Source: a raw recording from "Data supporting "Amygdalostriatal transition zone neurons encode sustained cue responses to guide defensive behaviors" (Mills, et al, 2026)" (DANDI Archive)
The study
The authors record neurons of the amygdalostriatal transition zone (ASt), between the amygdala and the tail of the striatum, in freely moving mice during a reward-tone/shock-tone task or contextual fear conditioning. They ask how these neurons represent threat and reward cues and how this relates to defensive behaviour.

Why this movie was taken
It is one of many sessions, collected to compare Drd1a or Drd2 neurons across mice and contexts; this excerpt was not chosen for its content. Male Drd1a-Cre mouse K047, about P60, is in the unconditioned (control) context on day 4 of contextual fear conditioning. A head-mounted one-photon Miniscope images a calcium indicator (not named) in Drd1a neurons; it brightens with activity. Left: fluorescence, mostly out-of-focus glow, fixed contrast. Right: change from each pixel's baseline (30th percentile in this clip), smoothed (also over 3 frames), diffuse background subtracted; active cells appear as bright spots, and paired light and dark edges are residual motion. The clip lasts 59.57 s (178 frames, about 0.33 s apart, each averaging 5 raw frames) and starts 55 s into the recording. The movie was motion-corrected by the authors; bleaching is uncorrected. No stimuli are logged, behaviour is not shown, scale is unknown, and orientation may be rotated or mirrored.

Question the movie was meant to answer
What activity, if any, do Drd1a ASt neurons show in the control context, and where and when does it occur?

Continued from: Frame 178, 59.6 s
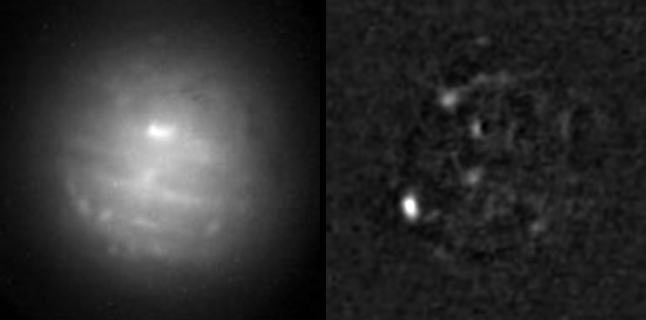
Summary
Drd1a ASt neurons are probably mostly GABAergic projection neurons that, as in striatum, stay quiet until converging excitatory input makes them spike. Calcium then enters quickly and is pumped out more slowly. Over this minute a few cells were usually active at once, mostly in turn, and many of the events were repeat bursts from the same cells. One cell was active at 0 s and cleared by 4 to 5 s, and a central neuron fired at 2 s and again at 12.1 s. An outer edge neuron fired from 14.8 s together with a neighbour and declined slowly. Five cells rose almost together at 22.2 to 22.5 s; three remained raised at 24.6 s after the tissue settled. The edge neuron surged again at 26.6 s and was still slightly raised at 34.3 s. A far-side cell fired at 7.1, 11.4, 34.7 and 47.5 s, the last time together with a neighbour. A wedge-shaped central cell fired at 10.4 and 39.4 s. An outer far-side cell fired twice near 54 and 56 s, and the edge neuron twice from 56 s to the end. The steadily bright structure mostly followed tissue shift, but its brief rises at 1.3 and 20.5 s were probably calcium.

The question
The movie answers most of it. Drd1a neurons are active in the control context: about 20 compact or elongated sources brighten in under a second, match raw spots and usually halve in 0.7 to 2.4 s. Measured tissue shift predicts only a small part of these signals, typically under a tenth. Activity is sparse and mostly staggered, strongest along one edge, with repeated central and far-side bursts. Exact cell counts remain unclear because of blur and out-of-focus light, and true synchrony is uncertain: the five-cell onset at 22.2 to 22.5 s only just exceeds chance. In a one-minute clip of the same mouse in the fear-conditioned context, many of the same sites brighten, and the steadily bright structure itself flares strongly, so it contains an active cell. Without behaviour or scale, and with one minute per context, the movie cannot show what drives this firing or whether it is specific to this context.

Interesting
1. The outer edge soma brightens at the same place at 14.8, 22.5, 26.6, 43.2 and 55.9 to 59.6 s. It halves in about 2 s after large bursts but in under 1 s after the small event at 43.2 s, so prolonged spiking or heavy calcium loading explains its long declines better than intrinsically slow clearance. It shows no comparable burst in the fear-context clip. I am fairly confident it is one cell, but unsure whether its firing depends on context. Full-session traces with spike inference, matched across contexts, could test this.

2. Thin lines light up with certain somata and fade sooner: at 18.5, 47.5 and 59.6 s beside one far-side cell, at 22.5, 54 and 56 s beside another, and at 56 s between the edge and central neurons. They are probably dendrites or axons taking up calcium at burst onset. Confidence is moderate, because they recur with the same somata, including when the tissue is almost still. Two-photon imaging of sparsely labelled cells could test it.

3. Neighbouring cells sometimes share an onset but not a decay (14.8, 22.5, 34.7, 47.1 s). In dorsal striatum, nearby projection neurons are co-active more than distant ones, probably through shared excitatory input [PMC12844889]. Confidence in shared input here is low. Event onsets coincide with tissue shift only slightly more than chance would give, so a link with movement is unproven. Demixed correlations against distance, with synchronised video and an accelerometer, could test both.

